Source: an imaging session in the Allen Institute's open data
# The stripes on the screen set how strongly shallow inhibitory neurons in visual cortex follow movement

A mouse in the opening stage of training faces a motionless pattern of stripes. Every seven seconds or so the stripes switch between horizontal and vertical, and a drop of water arrives. Both orientations pay the same, and the mouse behaves alike under both. The inhibitory neurons near the surface of its primary visual cortex nevertheless treat them very differently. While the animal sits still, their average activity is the same under either pattern. When it fidgets, their activity rises about two and a half times as much under horizontal stripes as under vertical ones. Two hundred micrometres deeper, movement has nearly the same effect under both.

The inhibitory population also holds more visual detail than one might expect. Nearly half of the cells distinguish two horizontal gratings that apparently differ only in where the light and dark bars fall, and the deeper cells carry a faint negative of that pattern for seconds after it has gone. These results come from one 15-minute session in one mouse.

## The circuit and the session

Cortical inhibition comes from several classes of neuron. Parvalbumin cells inhibit the cell bodies of excitatory neurons and closely follow local activity. Somatostatin (SST) cells inhibit dendrites and respond well to large, high-contrast patterns. VIP cells mainly inhibit other inhibitory neurons, especially SST cells, which inhibit them in return. VIP and neurogliaform cells are concentrated near the surface, while parvalbumin and SST cells become more common with depth. Other work has shown that locomotion excites many of these neurons, in a way that depends on visual context (Pakan et al., 2016; Dipoppa et al., 2018).

Here the calcium indicator jGCaMP8s was targeted to inhibitory neurons of all classes in a five-month-old female mouse. Two-photon imaging followed 814 cells about 9.5 times a second, in eight planes from 40 to 320 µm deep, each 400 µm across. "Shallow" will mean the 323 cells at 40–120 µm, roughly layer 1 and upper layer 2/3. "Deep" will mean the 298 cells at 240–320 µm, roughly lower layer 2/3. The class of each cell is unknown. Activity is given as the percentage change in fluorescence from baseline (ΔF/F).

The session is the standard first step of a change-detection task, in which water is free (Garrett et al., 2020). A static grating stayed on the screen and switched orientation 124 times, at intervals of 5.8 to 11 s. Strict alternation means that one orientation's effects could be the other's after-effects. Each came in two versions, half a turn apart. I take the 0° and 180° gratings to be vertical and the 90° and 270° gratings to be horizontal, by convention. Water followed each change by about 0.11 s.

The mouse licked after 101 of the first 106 changes but only 6 of the last 18, probably because it had drunk enough. The first lick typically came 0.39 s after the change. The mouse hardly ran, advancing less than a metre in all. Instead it rocked the wheel back and forth, with a lurch at most rewards and irregular bouts in between. "Movement" below means this fidgeting.

## 1. Shallow cells combine movement with orientation

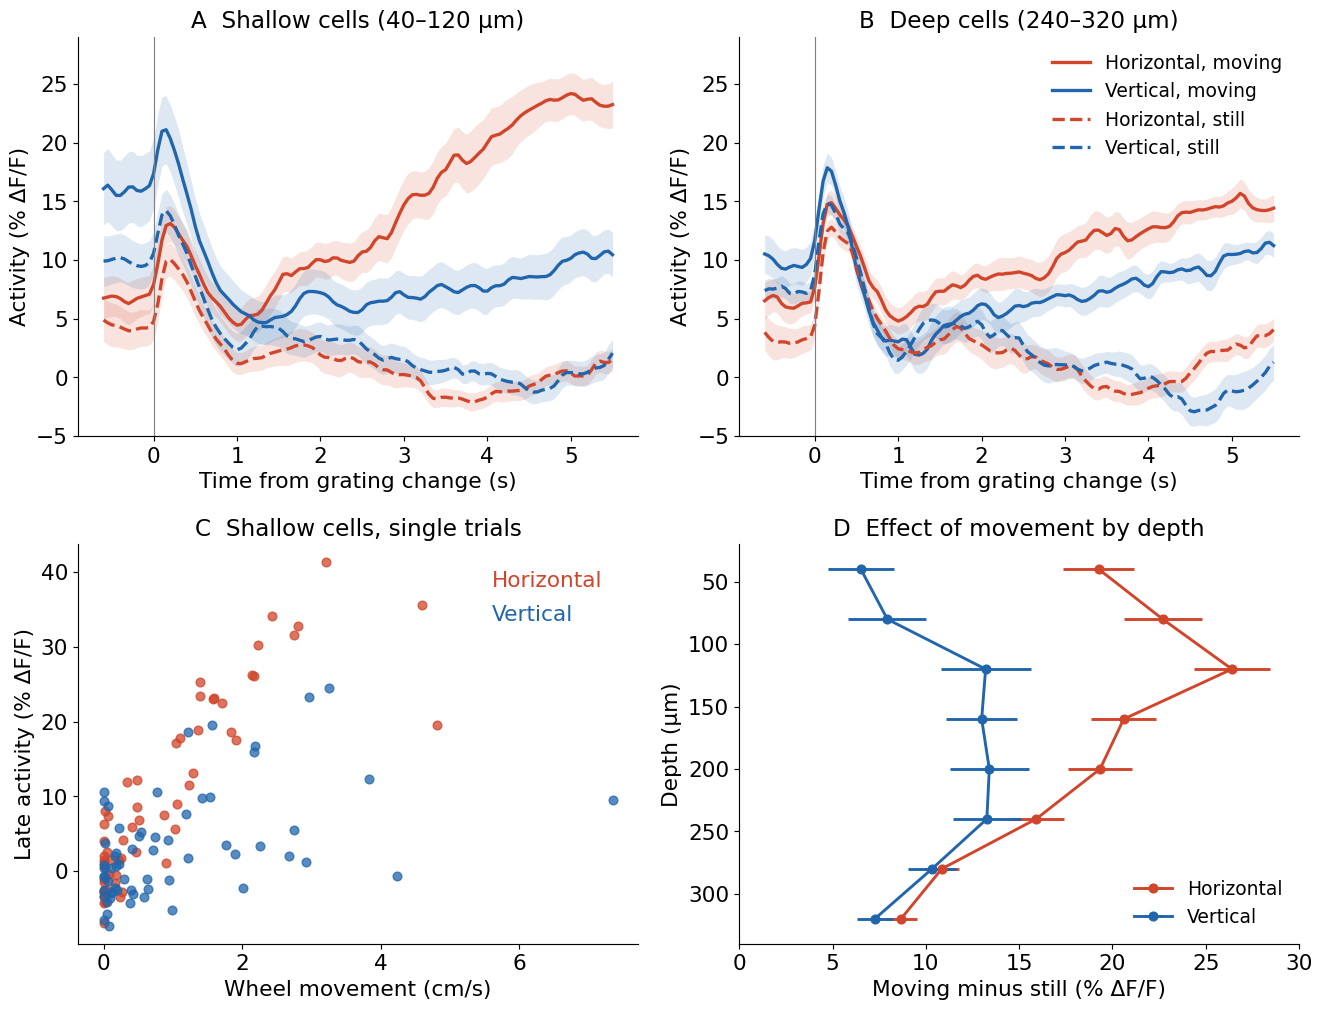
*A, B: Mean activity, with trials sorted by wheel movement 3–5.5 s after the change. Before time zero the other orientation was on the screen. C: Each dot is one trial, with activity taken at 4–5.5 s. D: The effect of movement at each depth. Bands and bars are standard errors across trials.*

Late in a presentation, 4 to 5.5 s after the change, shallow cells sat at baseline if the mouse was still. They averaged 0% ΔF/F under both horizontal stripes (28 trials) and vertical stripes (26 trials). If the wheel was moving at more than 1 cm/s, they reached 23% under horizontal stripes (23 trials) but only 9% under vertical stripes (20 trials). The effect of movement was thus 2.5 times larger under horizontal stripes (95% interval 1.7 to 4.3; p < 0.001 against shuffled orientations). The difference ran in this direction in 87% of shallow cells.

It faded steadily with depth. At 160–200 µm the ratio was 1.5. Deep cells were slightly more active under horizontal stripes even at rest, but movement added 13 percentage points under horizontal and 11 under vertical, a difference within chance, and the cells split almost evenly between the two.

The mouse did not simply move more under horizontal stripes. On the moving trials the wheel averaged 2.0 cm/s under horizontal stripes and 2.5 cm/s under vertical, and licking was similar. The effect appeared in both halves of the session, for both horizontal gratings, and on the 14 moving trials with no late licking. It was present in the raw fluorescence and was weaker in the surrounding mesh of fibres (ratio 1.7) than in cell bodies. Brain motion is an unlikely cause, since it should dim some cells as it brightens others. Under horizontal stripes, movement raised activity in 77% of all cells and lowered it in fewer than 1%.

The likely arrangement is that an arousal or movement signal reaches cells at every depth, and that visual input limits how far the shallow cells can follow it. Without pupil measurements, movement and arousal cannot be separated.

## 2. A ramp that resembles expectation depends on movement

Averaged over horizontal presentations, activity climbs for several seconds towards the next change and its reward. Between 1–2 s and 4–5.5 s, 48% of all cells rose significantly. In trained mice, VIP cells ramp up before an expected image and do so even when the animal is stationary (Garrett et al., 2020). It would be tempting to see the beginnings of that signal here.

The evidence is against it. Under vertical stripes, which led to the same reward, only 10% of cells rose. Shallow cells climbed by 15 percentage points on horizontal trials with movement and fell by 2 on horizontal trials without it. Nor did the mouse show anticipation: it licked 0.37 times per second just before a change, compared with 0.54 in mid-trial.

The ramp looks instead like a growing sensitivity to movement. At 1–2 s after a change, following the vigorous movements of collecting water, shallow cells stood at only 5% under either orientation. On 15 horizontal trials with steady movement throughout, they climbed from 8% to 26%. A switch to vertical cut this activity short, on average from 26% to 11% on 13 switches through which the mouse kept moving. One reading is that any fresh pattern holds these cells down, and that only under horizontal stripes does the hold wear off, over three to four seconds. Because water came with every change, drinking could also contribute to the early suppression.

## 3. A blank screen may also release these cells

The screen was presumably blank for about 20 s before and after the gratings. After the first few seconds of the final blank period, shallow cells averaged 16% ΔF/F, compared with 6% during the gratings, although the mouse moved only about a third as much. Deep cells also rose, from 5% to 12%. In the fifth of all cells that most preferred the blank screen, movement added 25 percentage points under horizontal stripes and 13 under vertical. The middle three fifths showed nearly the same ratio (19 and 11). Only the fifth that most preferred gratings lacked the effect, gaining about 9 under both.

A horizontal grating that has stood for several seconds may therefore act somewhat like no grating at all. The link is tentative, because one in eight equally short stretches of grating sorted the cells just as well. VIP cells are plausible contributors. They are known to be excited during locomotion and suppressed by high-contrast gratings, with contrast tuning opposite to that of SST cells (Millman et al., 2020).

Why should horizontal stripes lose their hold? My guess involves the eyes. In head-fixed mice, about 97% of rapid eye movements are roughly horizontal, and they average nearly 7° (King et al., 2023). A sideways glance drags vertical bars across the retina and renews the visual drive. The same glance slides along horizontal bars and changes little, so the pathway can adapt. A fidgeting mouse would keep refreshing vertical stripes, and with them the suppression of its shallow cells.

The eyes were not measured here, and two observations sit badly with this idea. The grating-preferring cells should have gained extra drive from movement under vertical stripes, and as a group they did not. Also, in roughly the first second of a spontaneous movement, shallow cells responded similarly under both orientations (9 versus 7 percentage points, 51 bouts, p = 0.39). The full difference seems to need sustained movement. An alternative is that these cells receive an input biased towards horizontal stripes, which shows itself only when arousal lifts them above threshold.

## 4. Each change recruits most cells briefly

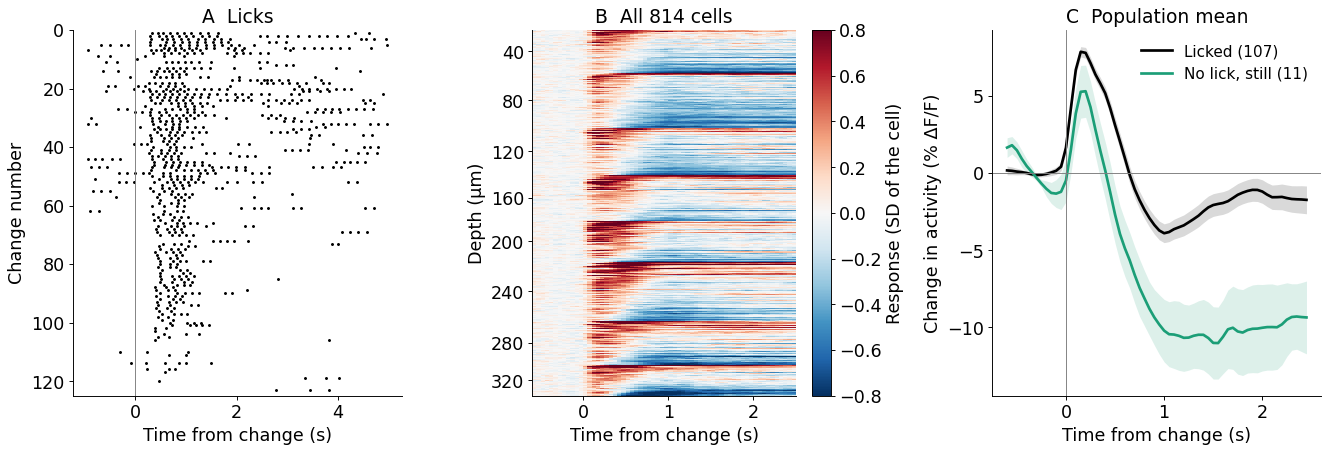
*A: Licks around each change. B: Each row is one cell's mean response, sorted within its plane. C: The population response with and without licking. Nine of the 11 still, lick-free trials were changes to vertical, which deepens their dip.*

A change excited 78% of the cells and suppressed 1% within its first 0.3 s. The surrounding fibres brightened about as much, and subtracting their light in full leaves 56% of cells excited. The population peaked about 0.2 s after the change, at 8 percentage points above its previous level, and had fallen halfway back before 0.5 s. The burst was largest at 200 µm (12 points) and smallest at 80 µm (4 points). In all, 55% responded to changes in both directions.

The burst is most likely visual. It peaked before the first lick, although its timing is uncertain by tens of milliseconds. The session's first grating, which brought no water, also evoked it. It survived, at a little over half its usual size, on 11 trials when the mouse neither licked nor moved. It shrank by about 30% from the first quarter of the session to the last, which could reflect habituation or fading thirst. Such a broad response is what one expects from inhibitory neurons that pool input from many differently tuned excitatory neighbours.

By one second, 54% of cells had dropped below their level before the change. This dip averaged 7 points after changes to vertical and less than 1 after changes to horizontal. It is therefore mostly the ending of the activity that horizontal stripes had allowed to build.

## 5. Inhibitory cells distinguish two gratings of the same orientation

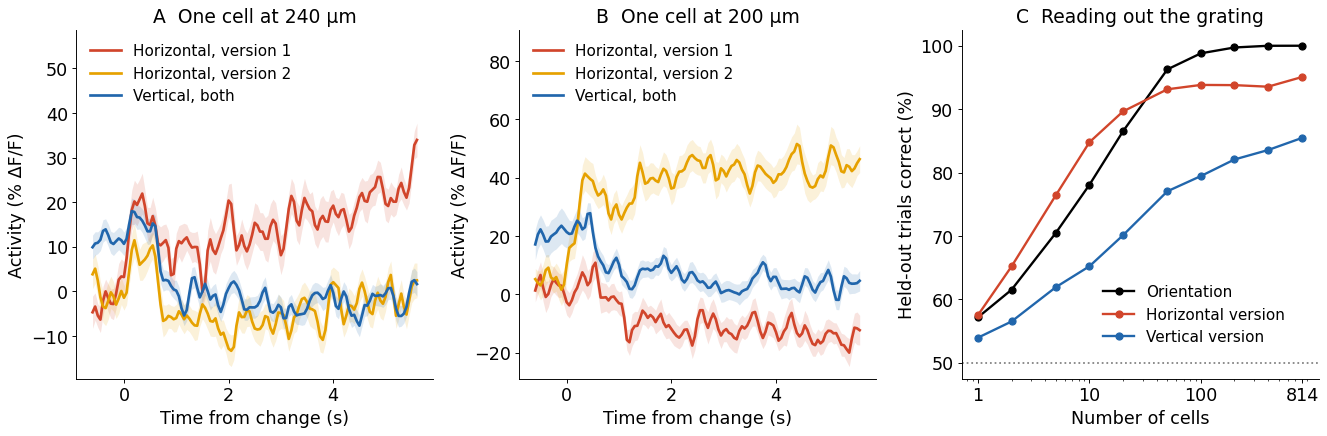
*A, B: The most selective cell for each version of the horizontal grating. C: Accuracy of a linear readout from randomly chosen cells, 2–5.5 s after the change. The dotted line marks chance.*

Turning a static grating through 180° leaves its orientation unchanged but can shift its bars, so that light falls where dark had been. The images were not available, so this shift is an inference, but the cells clearly saw a difference. From 2 to 5.5 s after the change, 47% of them distinguished the two horizontal versions once movement was allowed for (35% without that allowance). Of these 385 cells, 234 preferred one version and 151 the other, with a median difference of 11 percentage points. Preferences were stable between session halves (correlation 0.79). The selectivity belonged mainly to the sustained response, since only 2% of cells showed it individually in the opening burst.

Ten random cells identified the horizontal version on 85% of held-out trials, against 78% for orientation itself. Larger groups favoured orientation, which reached 96% with 50 cells and 100% with the whole population. The horizontal version levelled off at 95%. Shuffled labels rarely exceeded 64%, and licking and wheel movement gave no reliable clue to the grating. Deep cells were the better witnesses of orientation: 50 cells from one deep plane scored 98–100%, against 87–90% from a shallow plane.

The two vertical versions were much harder to tell apart. Only 9% of cells distinguished them, ten cells scored 65%, and the whole population scored 85%. This asymmetry fits the eye-movement idea, because sideways shifts of gaze would blur the position of vertical bars and spare that of horizontal ones. However, the vertical readout was no worse on moving trials than on still ones. The bars might simply have fallen less favourably on this patch of the visual field.

Preferences for the horizontal versions formed no columns. Selective cells within 50 µm of each other sideways agreed 53% of the time (61% within one plane), and cells over 300 µm apart agreed 52% of the time. A light or dark bar driving the whole patch uniformly cannot explain this. More probably, each cell inherits a bias from its own sample of inputs that prefer light or dark at particular places.

## 6. Deep cells carry a negative of the previous grating

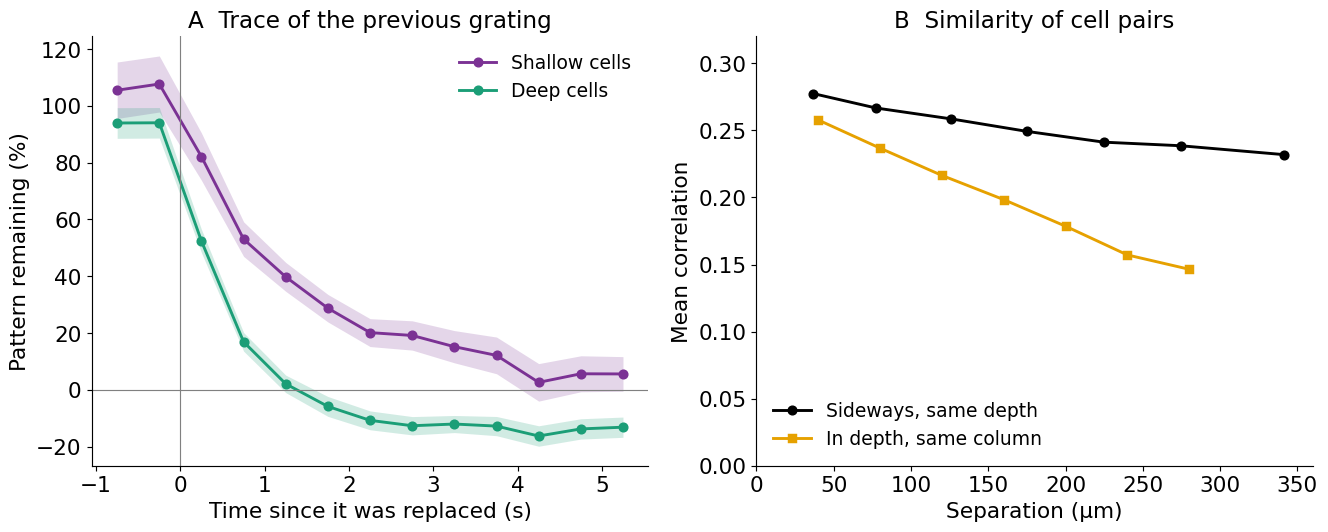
*A: How much of the activity pattern that distinguishes the two horizontal gratings remains after a vertical grating replaces them. Negative values mean that the pattern is inverted. B: Correlation between pairs of cells against their separation.*

More than two seconds after a horizontal grating had gone, the population still revealed which version it had been, on 87% of held-out trials. At 4–5 s shallow cells had sunk to chance, but deep cells still scored about 80%.

In shallow cells the old pattern simply lingered, at about a fifth of its original strength after 1.5–3 s. This remnant vanished when the slow decay of the calcium signal was discounted, so it need not mean continued firing.

In deep cells the pattern reversed. Cells that had been more active under the old grating were now less active, and the converse. The inverted pattern had 10% of the original strength at 1.5–3 s and 14% at 3–5 s (standard error 3 points each). A decaying calcium signal cannot change sign, and the reversal remained when that decay was discounted. As a control, the same cells showed no such pattern for the grating yet to come at 1.5–3 s. At 3–5 s they showed a borderline one (6%), so the later figure may be inflated.

The probable cause is adaptation, in which the inputs driven hardest by one arrangement of bars are left weakest afterwards. It resembles a negative afterimage, and could arise anywhere from the retina to the recorded cells themselves.

## 7. Activity is dense, shared and layered

These neurons were not sparse. Their signals rose and fell continuously, and fewer than 1% had the strongly skewed traces that mark rare bursts on a silent background. Large excursions, at least four times the frame-to-frame noise, occurred about twice a minute in the median cell and lasted 1.9 s at half height. These are episodes of raised firing, since single spikes cannot be resolved here.

One shared fluctuation accounted for 26% of the variance in half-second activity, and 95% of cells followed it in the same direction. It correlated with recent movement at 0.55. Ten cells explained 37% of the variance of movement in held-out stretches, 100 cells explained 63%, and the whole population explained 70%.

Shared activity weakened with depth. Shallow cells were nearly twice as correlated with each other (0.30) as deep cells were (0.16), although differences in signal quality may contribute. Within a plane, the mean correlation between two cells fell only from 0.28 at 20–50 µm apart to 0.23 at 300–400 µm. Along a column it fell from 0.26 at 40 µm apart to 0.15 at 280 µm. This steeper fall arose largely because the deepest cells were weakly correlated with all others, even those in their own plane (0.12). The gradient probably reflects the changing mixture of inhibitory classes with depth, with widely broadcast state signals dominating near the surface.

## What this suggests

In this mouse, at the first stage of training, inhibitory activity in the upper cortex changed character with depth. Deeper cells reported the grating most accurately, followed movement about equally under either orientation, and showed an after-effect that probably reflects adaptation. Shallow cells acted more as a group, and followed movement most strongly when a horizontal pattern had been standing for some seconds.

If many of those shallow cells are VIP cells, the cortex would be released from SST inhibition mainly when the animal is active and the visual input has gone stale. That remains a hypothesis, which needs identified cell types and eye tracking to test. The session does show that a slow rise before a reward can come from fidgeting combined with the stimulus. Ramps seen later in training should be compared with this starting point before they are credited to learning.

